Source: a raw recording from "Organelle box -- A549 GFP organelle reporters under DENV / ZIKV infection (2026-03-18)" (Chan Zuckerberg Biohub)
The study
Live A549 human lung adenocarcinoma cells, each well carrying one GFP-tagged organelle marker, were imaged in 3D every 6 h on a spinning-disk confocal, either uninfected (two wells) or with dengue or Zika virus. For this marker there are 9 dengue fields, 9 Zika fields and 18 uninfected fields.

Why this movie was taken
It is one field of the dengue well (C1), part of a collection made to follow organelles under infection; nobody chose it for what it shows. Left: GFP-tagged MAP4, a marker for microtubules, as the archive's maximum projection, which may not span the cells' whole depth. Right: label-free phase of the same field, one plane. There are only 4 frames, at 0, 6, 12 and 18 h after the first; filming began a few hours after virus was added, dose not given. Scale 0.353 µm per pixel. Contrast is fixed, with gamma 0.7; the brightest parts can saturate. No channel reports which cells are infected, and the predicted nucleus and membrane channels are not shown. Cells can move, divide or detach unseen between frames. Bleaching, drift and focus are uncorrected.

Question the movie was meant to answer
In a well given dengue virus, do the microtubule marker, cell shape or cell number change over 18 h, and if so, how?

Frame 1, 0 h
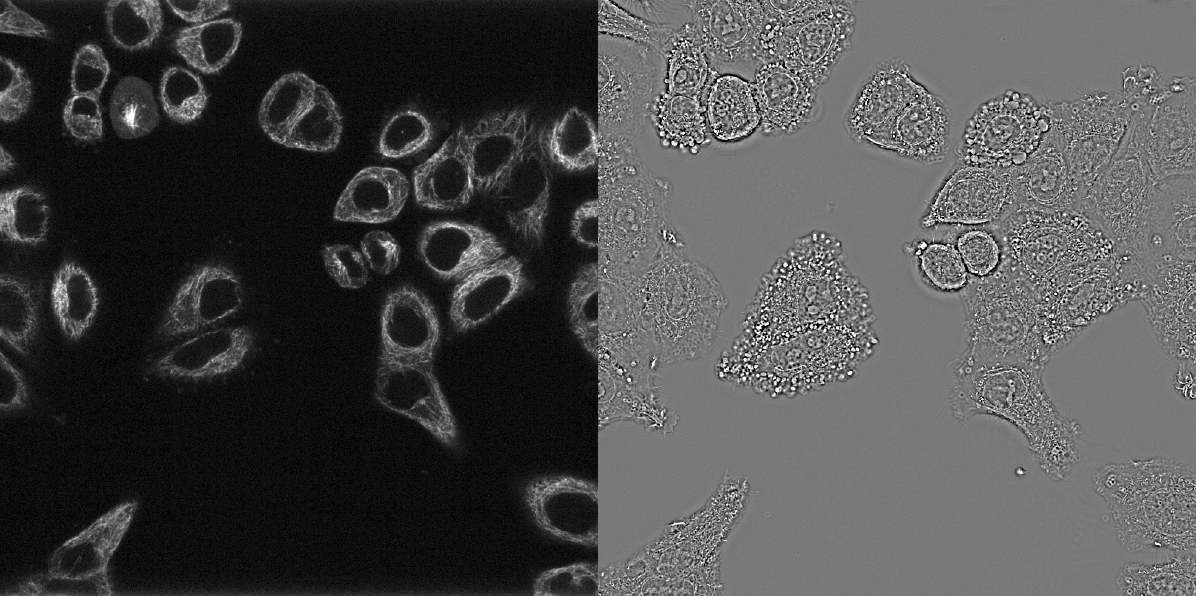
These A549 lung epithelial cells are mostly in interphase, with their microtubule arrays intact a few hours after dengue virus was added. MAP4 binds along the sides of microtubules and helps stabilise them, so its GFP tag traces the tracks that motors use to move cargo and position organelles. Filaments wrap each MAP4-poor nucleus and fan toward the cell edge. Phase shows thin margins reaching well beyond the MAP4 signal, but the projection may miss the lowest microtubules, so those margins need not lack them.

The population is cycling. A rounded cell in the upper cluster has gathered MAP4 into a compact spindle against a diffuse cytoplasmic pool, as expected when mitotic phosphorylation weakens MAP4's binding. Two small, rounded neighbours with coarse bundles are probably daughters that have just divided and not yet respread.

Dengue replicates on remodelled ER membranes, and related Zika virus gathers microtubules around its replication sites in other cells. The experiment asks whether comparable remodelling, shape change or cell loss follows here. Several cells already have beaded, bleb-like margins, perhaps from stress or retraction, but nothing marks infection, and perinuclear MAP4 is also normal. This frame is therefore a starting point, not an uninfected baseline.

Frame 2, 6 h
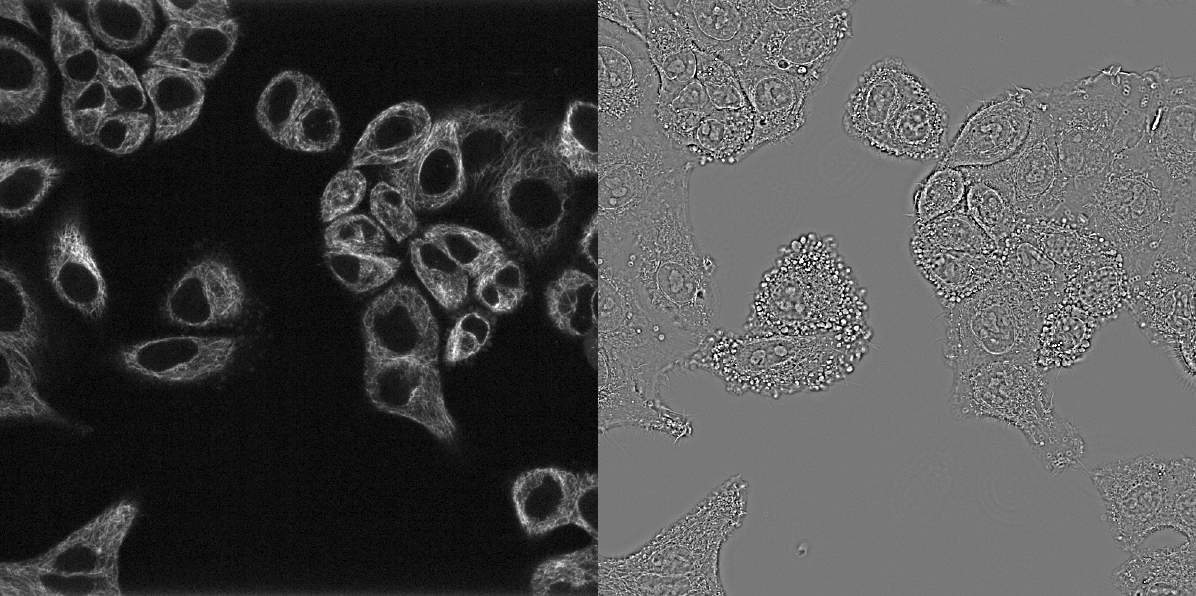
The population keeps dividing, with no sign of loss or microtubule collapse by 6 h. The upper cluster no longer has a spindle, and it holds one more interphase cell, so that mitosis probably completed and MAP4 returned to rebuilt interphase arrays. The two presumed daughters seem to have spread into a flattened pair, supporting the earlier reading. Beside them and further along the same cluster, more small cells crowd where fewer, larger ones lay, probably from several unseen divisions, though migration could contribute. A smooth, rounded cell cut off by the field's edge holds only diffuse MAP4, like the cytoplasm around the first spindle, so it is probably in mitosis too.

Elsewhere, cells reorganise their intact arrays. In the central pair, the upper cell's densest filaments have switched sides of the nucleus, while the lower cell reaches toward the neighbouring sheet. A bright cell at that sheet's margin now concentrates MAP4 at one end, suggesting polarisation; it looks solitary by MAP4, but phase shows it lying within the sheet. Nuclear or centrosome repositioning could explain these shifts without infection.

The central pair stays heavily beaded, but where a beaded cell stood in the middle cluster, probably the same cell is now smooth and elongated, so beading can reverse and need not mean death.

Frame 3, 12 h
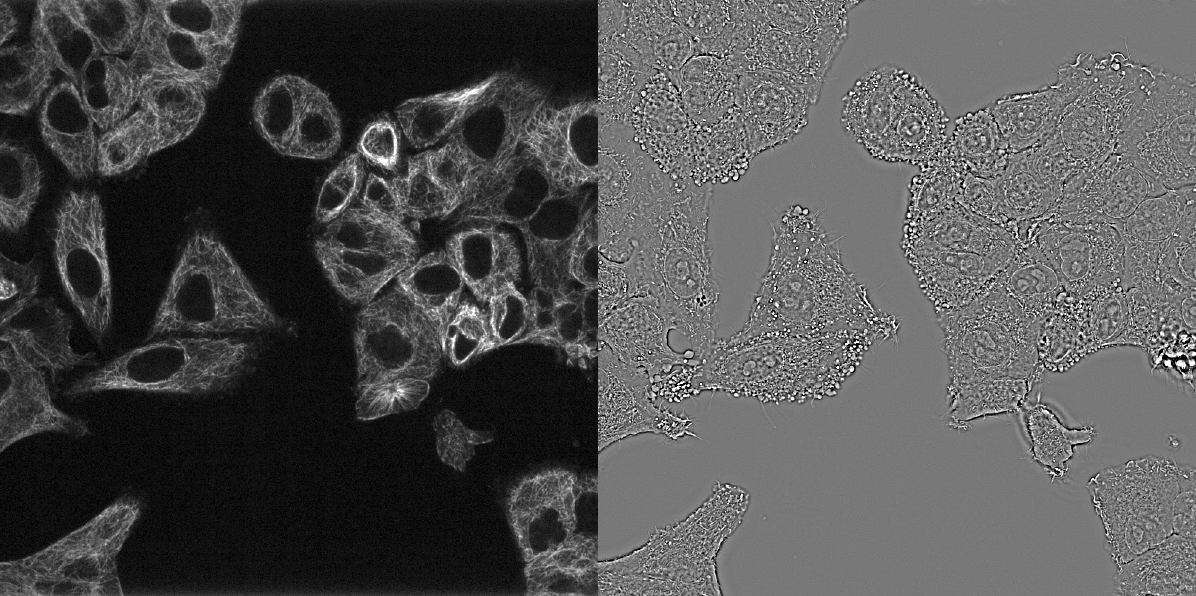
Cells cover about a tenth more ground than at 6 h and their microtubules stay filamentous, the opposite of a general infection-induced collapse. MAP4 is now detected over about 68% of the cell area, up from 53%, but this is not all growth: uninfected fields take a similar step, and the compact doublet's MAP4 area rises by a fifth while its outline stays unchanged. The projection has probably caught more of the flat, lower part of the cells. In the central pair, the upper cell's margin has drawn into a broad triangle and lost most of its beads, and the lower cell keeps many along its outer edge. Their beading was therefore at least partly reversible, but how far their microtubules advanced is uncertain. In the middle cluster, several crowded cells flatten and close gaps with the adjoining sheet.

One small cell in that cluster packs MAP4 into a thick ring, suggesting bundling during compaction. At the cluster's base, the trailing cell's former site holds a radial aster, probably centrosomal, with a small spiky MAP4-positive body just beyond it. Neither shows a clear nucleus in this frame, so they could be two daughters of an unseen division, a retracting cell and its detached tail, or a cell that moved in. One cell at the sheet's lower edge, near where the rounded cell lay at 6 h, has large refractile blebs and clumped MAP4. It may be dying, or blebbing after mitosis.

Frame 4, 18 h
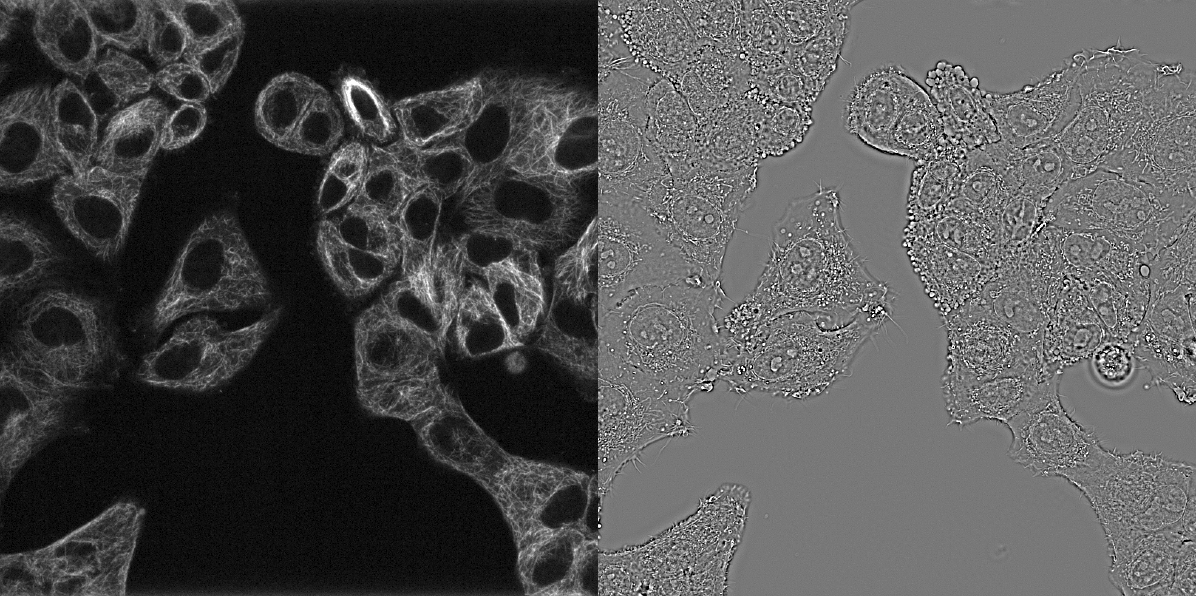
The epithelial cells are still rearranging and joining up, and most keep filamentous microtubule arrays to 18 h. A nucleated, well-spread cell now bridges the middle cluster and the lower sheet, where the small MAP4-positive body lay. The aster site keeps a weaker radial focus, and phase shows a nucleus beneath it, so the missing void at 12 h was no proof of a missing nucleus. Two nucleated cells now lie where one trailing cell was at 6 h. Division followed by respreading is the simplest reading, though a neighbour could have moved in.

In the central pair, the lower cell's MAP4 array draws back at its outer end, from about 67 to 50 µm long, while the upper cell's does not shorten. A MAP4-free gap opens between them, but phase shows ruffled, thin cytoplasm across it, so the microtubules parted more than the cells did. The ring-bundled cell elongated, with still denser MAP4 bundles around its nucleus and a heavily blebbed margin. Stress is possible, but an uninfected cell at the first time point has the same dense ring and beaded edge.

Most of the refractile blebs at the sheet's edge are gone. A granular round body about 12 µm across lies nearby and holds diffuse MAP4 without filaments. It is much smaller than the 20 µm mitotic cell at 0 h, so it is more likely a dying cell or fragment than a new mitosis, but its origin is unseen. Overall, no shared microtubule change or widespread loss appears.

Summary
A549 cells use microtubules to move cargo, position organelles, hold their shape and divide. MAP4 binds and stabilises these filaments, so its GFP tag shows how the arrays are arranged. At 0 h most cells were in interphase, one held a mitotic spindle and two small rounded neighbours were probably new daughters. By 6 h the spindle was gone, the presumed daughters had flattened, and a rounded cell with diffuse MAP4 at the field's edge was probably in mitosis. Smaller cells crowded the clusters, consistent with unseen divisions. By 12 h cells covered more ground and MAP4 filled more of each, though part of that step is probably imaging depth. One cell packed MAP4 into a ring, and a radial aster and a small spiky body replaced one trailing cell. By 18 h both sites held a nucleated cell, one of them bridging the middle cluster and lower sheet. The central pair's arrays parted, with thin cytoplasm still between them. The ring-bundled cell elongated and blebbed heavily. A small round body with diffuse MAP4 appeared, probably a dying cell or fragment. Most cells kept filamentous arrays throughout.

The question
The movie answers this partly. Microtubules did not collapse or rearrange in one shared way. Cells changed shape by spreading, crowding and joining, and cell-covered area grew by about a quarter over 18 h, from 55% to 69% of the field. Two other dengue fields grew by 19 and 32%, and three uninfected fields by 28 to 38%. MAP4's share of the cell area rose from 44% to 66%, with its largest step at 6 to 12 h. The uninfected fields step at the same time (36–44% to 51–58%), so the rise is mostly not a dengue response. The dengue fields sit somewhat higher at 12 h (64–68%), but they come from one well and also began slightly higher. Visible cell number rose, from the mid-thirties to the low or mid-forties by approximate count, though cells crossed the field's edge. Possible death was limited to isolated cells at 12 and 18 h. Beaded margins and rounded cells also occur in uninfected fields. No marked dengue effect is therefore visible, but without an infection marker the cells cannot be called unaffected. In another study, fully dengue-infected A549 cells still looked like mock at 28 h (PMC3966871), and Zika's microtubule cage formed within 20 h in the one study that reported it (PMC11891074).

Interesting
1. One cell bundled MAP4 around its nucleus at 12 h, more densely at 18 h, with heavy blebbing. It may be stressed, rounding up, infected or expressing excess MAP4. A blebbed cell with a fainter ring stood there at 0 h, and an uninfected field has a similar bright-ringed, beaded cell, so infection is not needed to explain it. Staining for dengue NS3, tubulin and cleaved caspase-3 would help separate these.

2. The central pair's beaded margins partly smoothed between 6 and 12 h as MAP4 appeared farther out. Microtubule regrowth might lower contractility, since GEF-H1 released from disassembling microtubules activates RhoA in other cells (PMC7399486). The smoothing is fairly certain, the advance is confounded by imaging depth, and the link is speculative. Full-depth imaging every minute with a membrane dye, with ROCK inhibition or low-dose nocodazole, would test it.

3. A compact doublet beside the middle cluster kept two closely paired nuclei for 18 h while others spread. A dark cleft lined by MAP4 on both sides runs between the nuclei at 18 h, with a boundary in phase, so two tightly adherent cells are likelier than one binucleate cell. Its persistence is probable rather than certain, because frames are 6 h apart. Membrane and nuclear channels would settle it; continuous tracking would show their origin.

